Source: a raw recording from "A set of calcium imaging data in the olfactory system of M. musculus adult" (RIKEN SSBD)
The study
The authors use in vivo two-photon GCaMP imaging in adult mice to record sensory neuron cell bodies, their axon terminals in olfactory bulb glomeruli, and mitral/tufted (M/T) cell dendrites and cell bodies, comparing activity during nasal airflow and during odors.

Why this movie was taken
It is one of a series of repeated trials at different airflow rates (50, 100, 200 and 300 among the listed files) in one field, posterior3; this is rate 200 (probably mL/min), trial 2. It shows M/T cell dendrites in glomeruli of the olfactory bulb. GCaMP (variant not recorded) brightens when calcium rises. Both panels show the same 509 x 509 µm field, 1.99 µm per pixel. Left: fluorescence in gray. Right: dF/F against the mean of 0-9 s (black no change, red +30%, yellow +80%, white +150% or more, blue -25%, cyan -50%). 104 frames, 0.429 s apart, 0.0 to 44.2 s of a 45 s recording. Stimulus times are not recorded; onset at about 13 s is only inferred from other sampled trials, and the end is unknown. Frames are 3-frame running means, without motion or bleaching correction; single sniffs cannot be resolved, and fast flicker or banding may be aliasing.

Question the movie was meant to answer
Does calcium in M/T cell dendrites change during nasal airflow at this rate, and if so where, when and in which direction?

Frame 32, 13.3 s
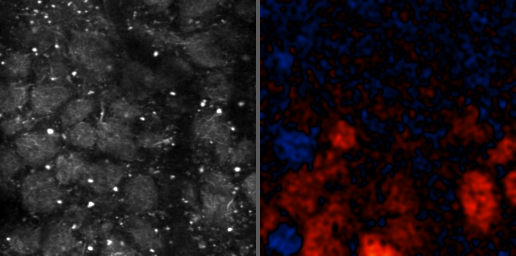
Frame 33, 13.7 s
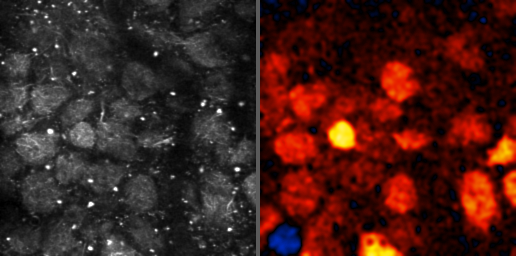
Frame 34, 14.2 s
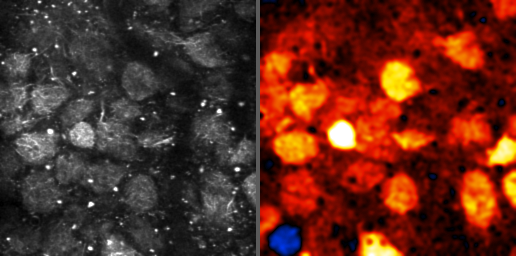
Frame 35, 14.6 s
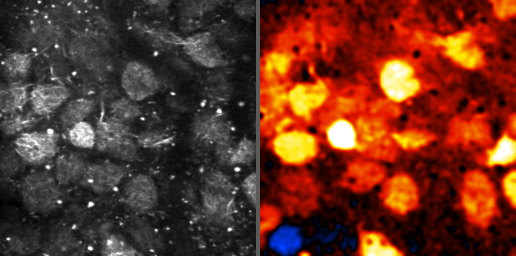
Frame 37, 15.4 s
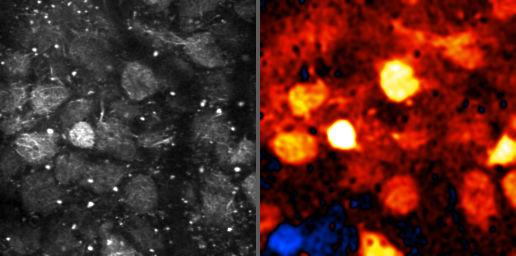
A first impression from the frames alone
One glomerulus shows a sustained calcium decrease during airflow, then overshoots. Seen: M/T tufts here lose calcium as most of the field gains it, reach about 22% below baseline by 15.0 s and hold there until about 24 s. They begin recovering at 24.5-24.9 s, cross baseline near 29 s and reach about 20% above at 32.6 s. The notes report the same decrease in the other three trials at this rate. Known: lateral inhibition or reduced receptor input can lower M/T calcium, and in odor work decreases nearly always came with reduced glutamate input [PMC8059884]. Inference: airflow may remove a tonic or breathing-linked input to this glomerulus, and the slow overshoot may reflect restored input or rebound excitability. The decrease lasts as long as the presumed airflow, whereas most excited glomeruli decline much earlier, so ordinary adaptation does not describe it well.

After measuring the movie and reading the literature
Airflow silences one smell-map unit for ten seconds
When air is passed through a mouse's nose, one cluster of smell-relay dendrites goes quiet for about ten seconds while most of its neighbours light up, in all six recordings checked, and at the two higher flow rates it then runs above its starting level for several seconds.

The test that would identify the cause - imaging sensory input in the same glomerulus, with a zero-flow control - cannot be run on these files, so what follows separates an observed event from an untested mechanism.

The olfactory bulb is organised in glomeruli, each fed by one receptor type. When air was passed through the nose many glomeruli brightened, but the mitral/tufted tufts of one corner glomerulus dimmed. From about 13 s fluorescence falls to a flat floor about 34% below baseline (about 22% in the display, whose offset is not subtracted), holds until about 24 s and crosses baseline at 29.6 s. The surround and bright puncta hardly change, drift is at most a pixel and one-way, and the structure stays sharp. The decrease appears in 6 of 6 movies at four flow rates.

A feature missing from the first report helps most. Before the stimulus this glomerulus flickers; during the dip the flicker falls to 10-16% of its former size in 6 of 6 movies, whereas the field median does not fall. Photon noise cannot explain that. It behaves like a continuously driven unit that has been switched off.

The overshoot is narrower than claimed. It exceeds the surround in 4 of 6 movies (200 and 300). At 50 and 100 the surround brightens more, and no specific overshoot remains or it is weak. The dip is shallower at 50 (25%) but similar from 100 to 300 (32-37%), with single trials at three rates, so a graded response is only hinted at. Other places also show weaker decreases.

Two explanations compete: loss of a tonic excitatory input, or inhibition from excited glomeruli. The main movie cannot separate them, because the brightest glomerulus stays active until the dip begins to recover. The low-rate trials help: excitation across the field fades about 20-fold by 20-23.5 s at 50 and 100, yet the dip stays at full depth and ends at the same time. This argues against inhibition scaled to visible activity, not against interneuron, out-of-field, feedback or saturating inhibition. I put lost input at about 55% and inhibition at about 32%.

The probable source, Iwata et al. 2017, could not be opened; the filename suggests its Figure 1E uses this series. The nearest paper opened, PMC6597857, reports that inhaling clean air suppresses a minority of tufted and mitral cells and proposes clearance of odours from the animal's own nose. Suppression by air is therefore known. What remains new is a ten-second, held silencing of one glomerulus, with an overshoot at the higher flows.

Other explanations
1. Lateral or feed-forward inhibition recruited by airflow (about 32%). For: starts within a frame or two of the excitation; at 200/300 the brightest glomerulus stays at +1.6 to +1.9 at 21-23.5 s, so in the main movie the timing fits; a related preprint explains M/T suppression by inhibition (PMC11908152). Against: at 50 and 100 visible excitation fades about 20-fold from its peak (0.35-0.38 to 0.02) with no loss of dip. Not excluded: interneuron, out-of-field or feedback inhibition, or inhibition that saturates at low drive.
2. Breathing, arousal or centrifugal change caused by the airflow (about 9%). For: basal glomerular activity depends on brain state and cholinergic input (PMC13116878). Against: ring nearly unchanged. No breathing trace exists.
3. Focus shift or drift (under 3%). Against: puncta and ring stable, drift small and one-way, same event in 6 of 6.
4. Return from a spontaneous high state (about 1%). Against: the dip floor is below every pre-stimulus frame; only the earliest frames of the fall in 300_2 look spontaneous.

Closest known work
Nearest: PMC6597857 (opened passages). Same - inhalation of clean air alone suppressed tufted cells (21/231) and mitral cells (2/89); 3/72 OSN-terminal glomeruli showed inhalation-linked suppression (whether clean air in all three is unclear from the passage); removal of nasal odours proposed. Different - phasic, single 0.25 Hz inhalations, mostly single cells. What is left as new: about ten seconds of held silencing of one M/T glomerulus at four flow rates with loss of fluctuation, plus an overshoot at 200-300.
PMC8059884 (opened passages): M/T calcium decreases almost always with glutamate decreases; inhalation can lower glutamate, likely clean air; mostly odours, no flow series.
PMC13116878 (opened passages): glomerulus-specific basal activity partly driven by OSNs and airflow; clean air gave no significant overall change.
PMC11908152 (opened passages): M/T glomerular suppression deepening with excitation, to odours, explained by inhibition.
PMC12506969 (opened passages): airflow and inhibitory-network calcium; no suppressed M/T glomerulus in the passages read.
Wu et al. 2017 (PMC6596515) and Economo et al. 2016 (PMC6474342) are relevant but not openable.

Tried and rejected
Rejected as causes: drift and focus, saturation and black clipping, dimming of the surround, chance fluctuation. The 3-frame averaging and the lack of motion correction cannot create a ten-second local dip, and averaging acts equally before and during it, so it cannot cause the loss of fluctuation; it does blur onset by about one frame. dF/F to 0-9 s sets the size but the dip is also in the gray panel. The movie covers 44.2 of 45 s, so the overshoot is not a cut-off artefact; slow bleaching or drift cannot produce a rise that then declines.
Went against the reading: overshoot not specific at 50 and 100; depth nearly the same at 100-300; sustained excitation at 200/300 matches the dip's duration; other places also decrease and later brighten; baseline correlation with other glomeruli inconsistent in sign, so no shared source found; no reliable onset lead over excitation. Searches for a sustained air-only M/T decrease with overshoot found no match.

